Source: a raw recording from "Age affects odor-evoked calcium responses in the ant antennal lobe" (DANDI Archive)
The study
The authors image odour responses in the antennal lobe of living clonal raider ants (Ooceraea biroi) and ask whether odour coding differs between ants about two weeks old (nurse-like) and two months old (forager-like). Ants received five general odorants or two alarm pheromones, at 3% or 48% in paraffin oil, or the solvent.

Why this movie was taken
It is one of many recordings made for that comparison, not chosen for its content. A 60-day-old worker received 48% 4-methyl-3-heptanol (alarm pheromone), triggered from 2.4 to 7.4 s. GCaMP6s in Orco-positive olfactory sensory neurons reports calcium in their axons in the glomeruli, by volumetric two-photon imaging. Right antennal lobe; up is lateral, right is anterior. Top row: mean of 4 planes 25-70 µm deep; bottom row: mean of 4 planes 85-130 µm deep. Left: fluorescence, contrast set per row. Right: change from the mean of the first 3 volumes (dark grey none, brighter a rise, black a fall). 40 volumes, 1.21 s apart, 0-47.18 s; pixels 0.385 µm. Only 8 of 33 planes are used, so other glomeruli are missed. Planes were aligned in x and y only; depth shifts can cause flicker or bright and dark mottling, and bleaching slow dimming.

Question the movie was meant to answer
Does calcium in the antennal lobe change around the odour, and if so where, when and in which direction?

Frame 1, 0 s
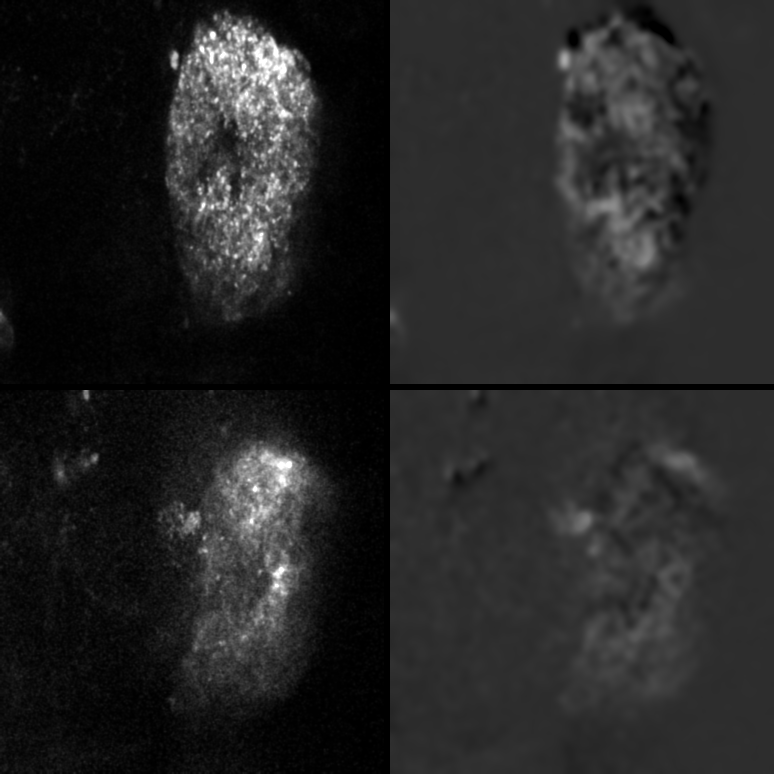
The Orco-positive olfactory sensory neurons send their axons from the antenna into the antenna's first brain relay, the antennal lobe, where they end in glomeruli. In insects generally, axons sharing a receptor type converge on the same glomerulus and synapse there with projection neurons and local interneurons, so an odour is represented by which glomeruli are active. Earlier work in this ant found that alarm pheromones activate only a few glomeruli. This trial asks whether a strong dose of one, 4-methyl-3-heptanol, raises axonal calcium in particular glomeruli of an older, forager-like worker.

At 0 s the odour is still more than 2 s away, so the lobe is at rest. GCaMP6s already outlines it: labelled terminals pack the shallower neuropil as fine puncta around a darker core, probably poor in sensory endings. The deeper neuropil is dimmer and patchier, with stronger signal laterally and along part of its anterior side. This brightness reflects sensor amount, axon density and resting calcium together, so it does not mark active glomeruli.

The axons show mixed rises and falls from baseline, including a dark lateral-to-anterior rim. Because this volume is part of that baseline, slight tissue movement is likelier than spontaneous firing, and a real response must exceed this mottling.

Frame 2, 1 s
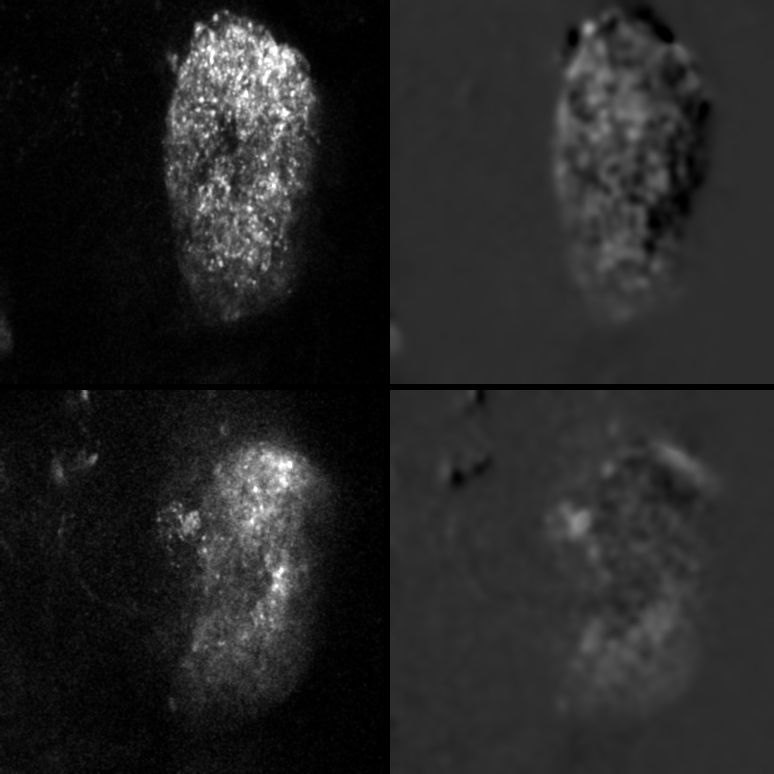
The sensory axons are still at rest, more than a second before the odour trigger, and no glomerulus has switched on. In the shallower neuropil, the patches of apparent rise seen medially at 0 s have broken up into fine mottling, and some puncta have rearranged slightly. Their overall brightness changes by only a few per cent, so those patches were not sustained calcium signals.

What persists is paired: the anterior rim stays below baseline, now further medially, while the posterior edge stays slightly above it. In the deeper neuropil, the small posterior cluster of labelled processes and the anterior-lateral edge also stay raised. Opposite changes at opposite borders point to a displaced lobe rather than to firing in particular axons, yet the outline has not moved measurably between these two volumes.

Because the baseline averages only three volumes, places high in both of the first two must be low in the third, and vice versa. The mismatch therefore probably belongs to the third baseline volume, at about 2.4 s. A reversal then would reflect movement and should not be read as an immediate pheromone response.

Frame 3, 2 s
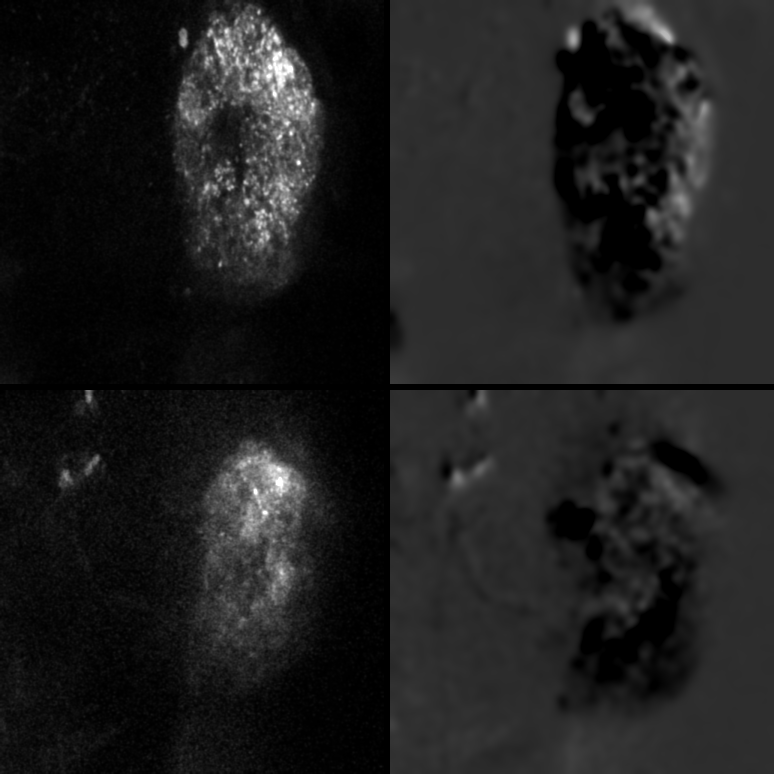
The antennal lobe has moved, and the sensory axons show no convincing pheromone response. In the shallower neuropil, the labelled outline shifts anteriorly by about 3 µm, its medial end draws back, the sensor-poor core widens and different puncta appear. The small bright structure beside the posterior-lateral edge, faint at 1 s, is bright again but in a new place. Deeper, the posterior cluster of processes disappears and the medial neuropil dims. Because whole structures appear or vanish, the planes probably now cut the brain at a different depth; a calcium drop in the axons would leave the outline in place. Body or gut movement could shift the brain this way, but neither is visible here.

The rise along the anterior rim and the broad fall elsewhere are the predicted reversal, so they suggest neither activation nor inhibition. This volume falls right at the trigger, leaving little time for odour to act. Its dimness also pulls the baseline down, so later rises in the deeper neuropil will look somewhat larger than they are.

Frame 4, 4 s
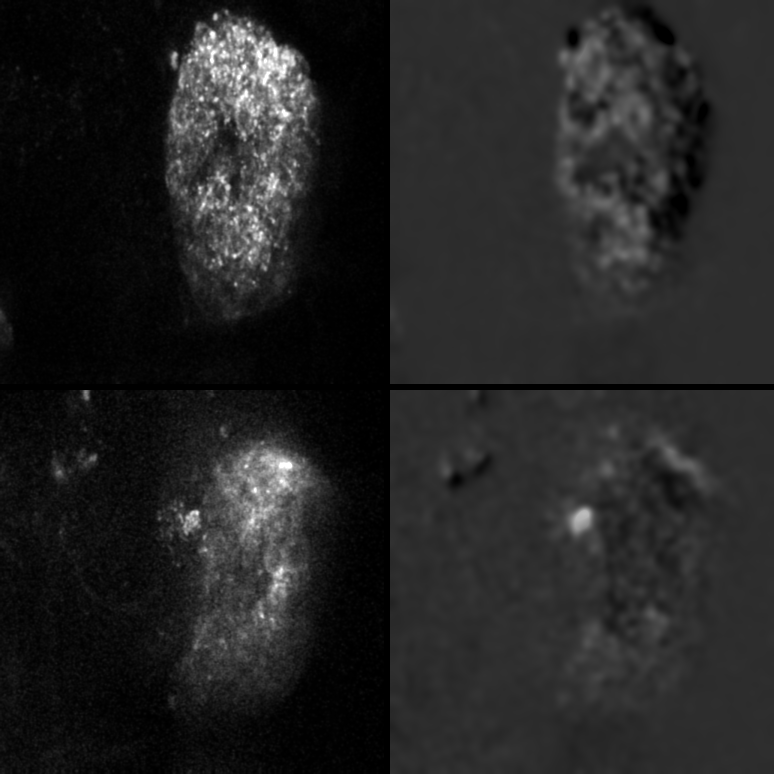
The lobe has settled back near its pre-odour position, and the sensory axons still give no clear pheromone response about 1.2 s after the trigger. In the shallower neuropil, the outline moves posteriorly and the medial end extends again. Deeper, the posterior cluster of processes reappears and the medial neuropil fills in. Several structures recovering together supports a brief brain displacement at 2 s, rather than calcium falling and recovering in the axons.

The posterior cluster now gives the strongest rise. Its return after the displacement explains part of this, but its bright part is also about 40% brighter than in the two undisplaced volumes before the odour. Early calcium entry is possible; however, the brightest point lies slightly more laterally than before, so the cluster may simply be cut at a slightly different depth. The milder medial patches and the darkened anterior rim in the shallower neuropil look much as they did before the odour.

Odour may only just be reaching the antenna, and GCaMP6s rises slowly. A real response should therefore grow in one glomerulus-sized spot over the next volumes while its neighbours stay steady.

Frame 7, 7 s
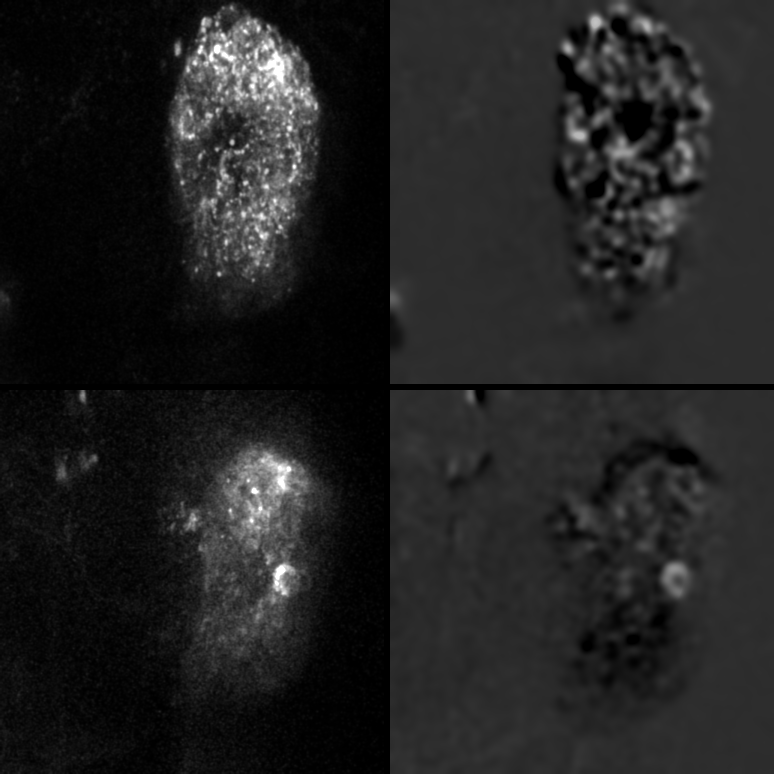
A first candidate pheromone response appears in the deeper neuropil, where sensory axons on the anterior side, midway along the lobe, rise above baseline. The rise is faint at about 6 s, while the lobe is still steady. By 7 s, near the end of the odour, it is a compact bright ring around a dimmer centre. This fits a single glomerulus with Orco axons ending mainly in its outer shell, as in many hymenopterans. Calcium entering active terminals would probably brighten just this ring and leave its neighbours unchanged.

The lobe also shifts again at 7 s, which could sharpen or exaggerate the ring. In the shallower neuropil the puncta rearrange, the core darkens and other ring-like outlines appear among mixed rises and falls, so none of these counts as activation. Deeper, the posterior cluster held steady until 6 s, then faded with the shift, which supports displacement over odour. The candidate is stronger because its rise began before the shift; persistence once the lobe settles would confirm it.

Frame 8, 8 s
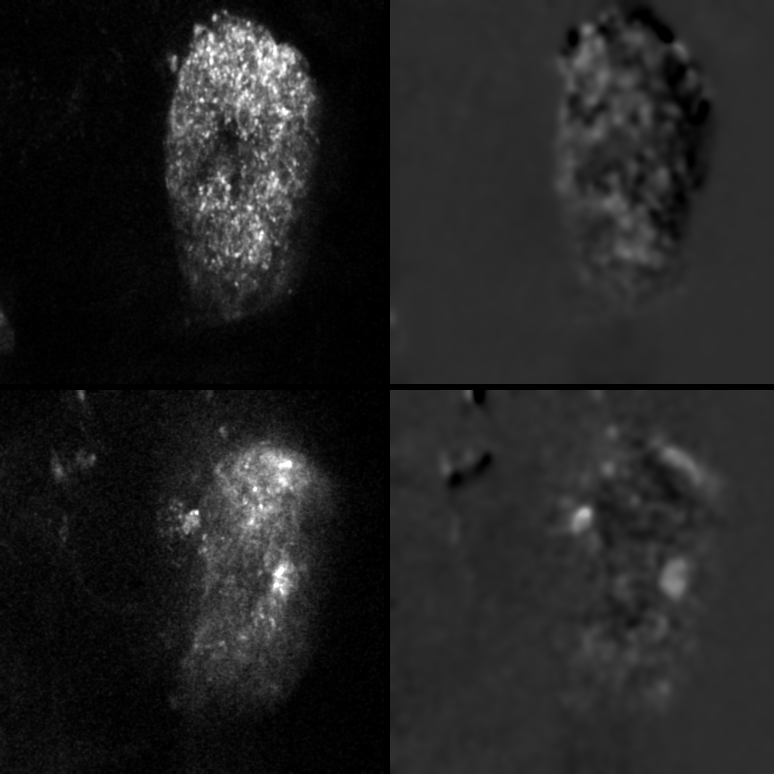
The candidate glomerulus passes its first test: its sensory axons stay about 20% brighter than before the odour in the same anterior, mid-lobe spot of the deeper neuropil, although the lobe has moved back and odour delivery ended about a second ago. A displacement artefact should have faded with the return, so a pheromone-evoked calcium rise is now the likelier reading. Lingering odour, continued firing and the slow decay of GCaMP6s could each keep the signal up after the valve closes.

The ring has become a more filled patch. Probably the planes now cut the glomerulus nearer its axon-rich shell, so this is not evidence that calcium spread inward.

A second, much fainter rise of about 15% appears at the anterior-medial tip of the deep neuropil, where axons were flat until 6 s. It is too small to call from one volume. Most other signals follow position. In the shallower neuropil the strong mottling at 7 s subsides, leaving a lowered anterior rim and mild medial rises like those at 4 s. The posterior cluster brightens again as the lobe returns, as it did after the 2 s displacement, so it remains a weak candidate.

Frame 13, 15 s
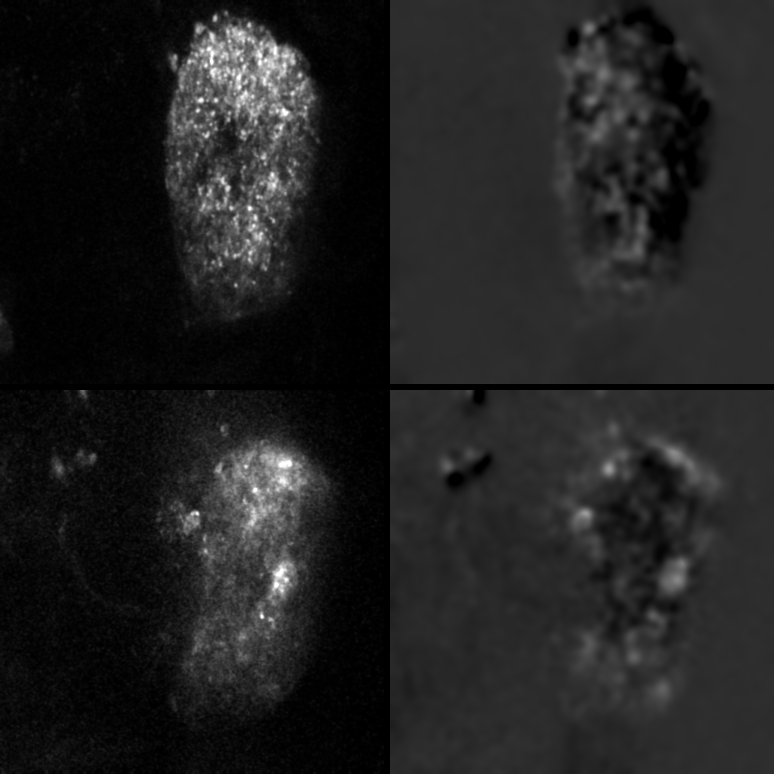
The candidate glomerulus stays active after the odour ends: sensory axons in the anterior, mid-lobe spot remain about 20% above their pre-odour level at 15 s, more than 7 s after odour shutoff. The lobe keeps nearly the same position throughout, so this persistence is harder to blame on the 7 s displacement, although a small lasting depth offset remains possible. GCaMP6s usually decays within a few seconds, so its kinetics alone probably cannot explain such a plateau. Lingering pheromone or continued receptor firing is likelier. A dimmer centre returns briefly near 11 s, consistent with axons concentrated in the glomerular shell.

A second focus now stands out at the anterior-medial tip of the deep neuropil. Its axons brighten to nearly 40% above their pre-odour level by about 10 s and hold there to 15 s, while neuropil beside them does not rise. This is probably a second responding glomerulus, recruited slightly later than the first, though its place at the lobe's edge makes it more sensitive to depth.

The posterior cluster instead fades steadily while the lobe holds still, so displacement alone no longer explains it; decaying calcium or slow depth drift could. The deep lateral-to-central neuropil and the shallow anterior side sink further below baseline, which fits bleaching or drift at least as well as inhibition of sensory terminals.

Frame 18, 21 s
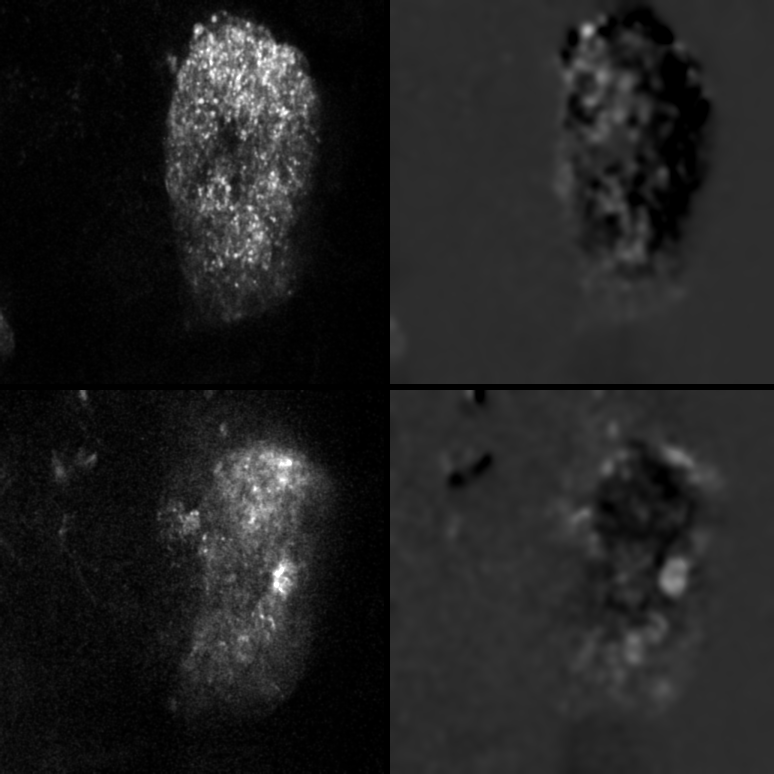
The candidate glomerulus stays active and even strengthens: its sensory axons brighten from 15 s to about 30% above their pre-odour level at 18-19 s, then ease only slightly by 21 s, almost 14 s after odour shutoff. Its edge stays sharp and adjacent neuropil does not brighten with it, as expected if one receptor-defined set of axons holds raised calcium. A late increase, however, is not simple GCaMP6s decay. Lingering pheromone with continued firing could sustain the signal, but slow depth drift may bring more of this glomerulus into the planes.

The focus at the anterior-medial tip behaves differently: its axons stay high to about 17 s, then decline to about 20% above pre-odour level by 21 s. Two spots on different courses are harder to explain by one movement of the lobe, and suggest receptors that switch off at different rates.

The posterior cluster keeps fading, and the lateral deep neuropil settles into a rounded zone below baseline. Inhibition of sensory terminals could contribute to that fall, but drift or bleaching is likelier. The plateau's exact size is therefore uncertain. The other faint medial rings persist with little growth, so I would not count them as activated.

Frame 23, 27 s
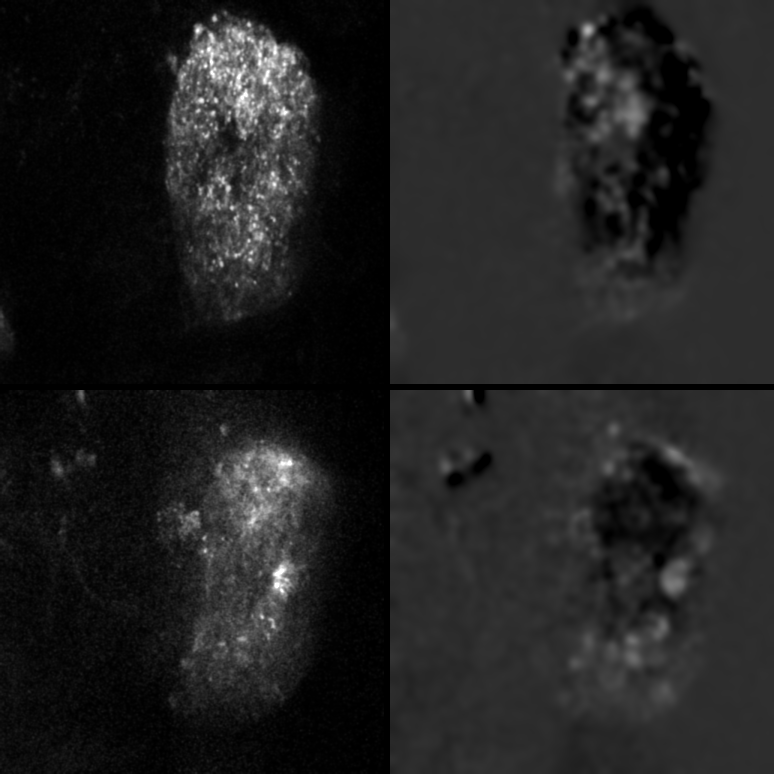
Sensory axons just lateral to the shallow sensor-poor core brighten abruptly late in the interval. They are flat at 24 s, rise at 25 s and are about 50% brighter by 27 s, filling an elongated strip roughly 17 by 5 µm. No other part of the shallow neuropil steps with it and the lobe does not move, so a local calcium rise fits better than drift. The strip had been dimming with the rest of the shallow neuropil, so it ends only about 10% above its pre-odour level. It comes almost 20 s after odour shutoff, and a direct pheromone response is unlikely; spontaneous firing of one receptor class or a late network effect are guesses. A very local tissue movement cannot be excluded.

The deep candidate glomerulus remains clearly above baseline, but its axons weaken slowly from 23-24 s, probably as calcium begins to fall. The anterior-medial tip focus also stays about 20% above its pre-odour level. Medial ring outlines become slightly clearer while the shallow anterior side and deep lateral neuropil darken further. Such gradual changes across many glomeruli suggest continuing drift, with bleaching probably adding to the falls, more than newly recruited odour responses.

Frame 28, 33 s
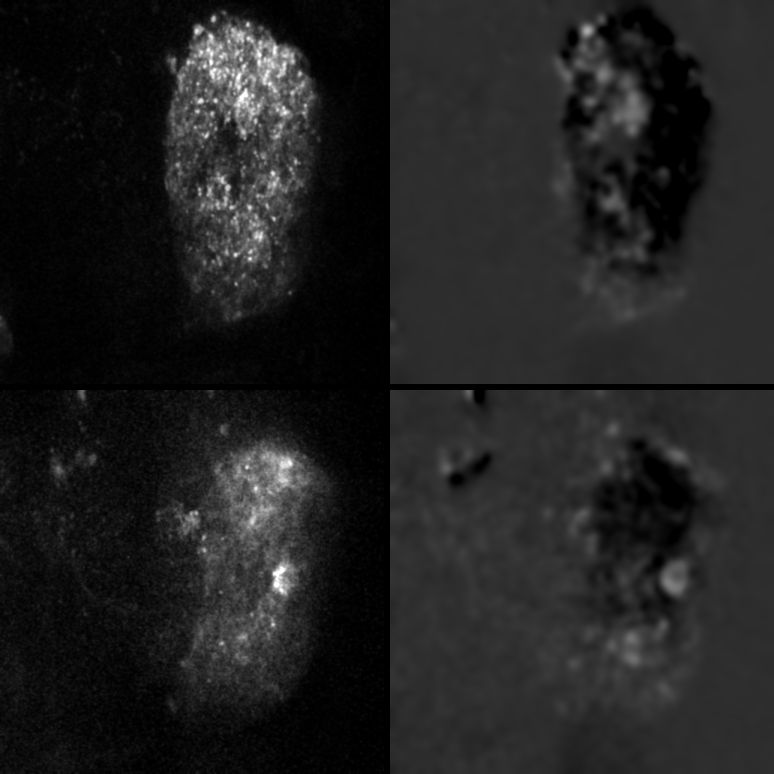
The candidate glomerulus still holds its sensory-axon calcium above baseline at 33 s, over 25 s after odour shutoff, with no clear decline since 27 s. The decay suggested at 27 s therefore has not continued. Its dimmer centre and brighter rim come and go through the interval, as they did earlier. Slightly different cuts through a shell of axon endings explain this better than renewed firing. The location remains convincing, but retained pheromone, prolonged receptor firing and a lasting depth offset cannot be separated as causes of the plateau.

The focus at the anterior-medial tip continues its slow decline, from about 20% to 13% above its pre-odour level, while the candidate holds steady. The two sets of axons therefore still follow separate courses.

The shallow strip lateral to the core holds its new level without growing or clearly decaying. A brief spontaneous burst is therefore less likely than a sustained calcium rise, and gradual drift does not readily explain its abrupt start. The deep medial rings partly fade, which gives no support for recruitment of further glomeruli. Lateral deep axons stay below baseline without a new step.

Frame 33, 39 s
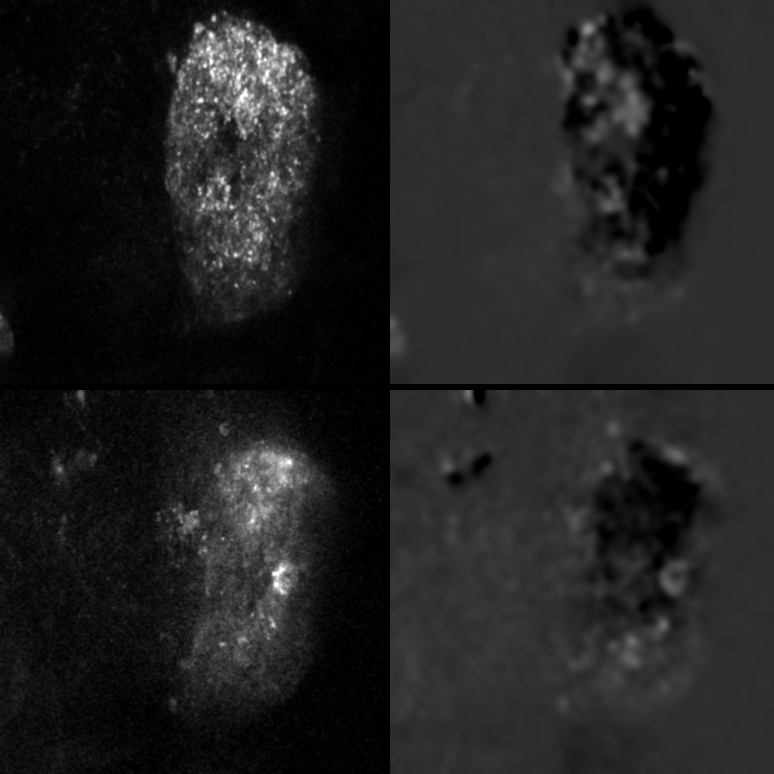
The candidate glomerulus weakens late in the interval. Its sensory axons stay about 15-20% above their pre-odour level to 36 s, then fall to 10% by 38 s and about 6% by 39 s, over 31 s after odour shutoff. Neighbouring neuropil is by now dimmer than before the odour, so this glomerulus still stands out against it. The centre falls most, leaving a thinner ring that is still brightest on its posterior side in the fluorescence. A slow loss of calcium as pheromone clears or receptors stop firing would lower the signal, but losing the centre first fits better with planes cutting the axon-rich shell at a slightly different depth. Both may contribute.

The focus at the anterior-medial tip reaches its pre-odour level by 39 s. Its smooth fall over about 20 s looks more like calcium decay than an abrupt change of position.

Some depth drift continues: the mild rise at the shallow medial end fades, while a separate labelled structure posterior and medial to the lobe, seen intermittently before, brightens. The shallow strip lateral to the core stays near its raised level, so a burst of firing looks still less likely there. No further glomerulus switches on, and the lateral deep axons remain below baseline.

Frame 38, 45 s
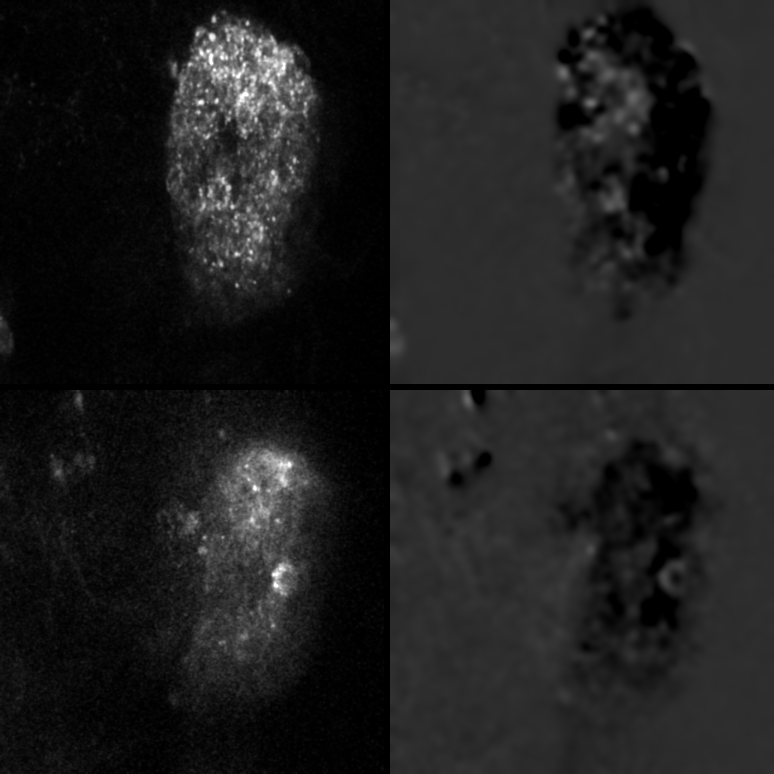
The candidate glomerulus has returned to about its pre-odour brightness: its axons fall from just above that level at 40 s to slightly below it from 42 s, almost 35 s after odour shutoff. It still stands out because the surrounding neuropil has dimmed more, so some raised axonal calcium may remain beneath the general dimming. The ring fades at 42 s, is slightly clearer by 44 s, then becomes a thin crescent around a dark centre, although its posterior wall stays bright in the fluorescence. This uneven course supports a changing cut through the axon-rich shell on top of slowly falling calcium.

The anterior-medial tip focus hovers at or just below its pre-odour level until 44 s, so its response has ended.

A wider change comes between 44 and 45 s. The deep medial rises and the lateral-anterior rim vanish together, the posterior cluster drops below baseline, and the shallow medial end dims. Such an abrupt loss across unrelated structures fits another small depth shift far better than many receptor classes falling silent at once. A shift removes active and silent glomeruli alike, so it says nothing about which of them responded earlier. The shallow strip lateral to the core persists, and no new glomerulus switches on.

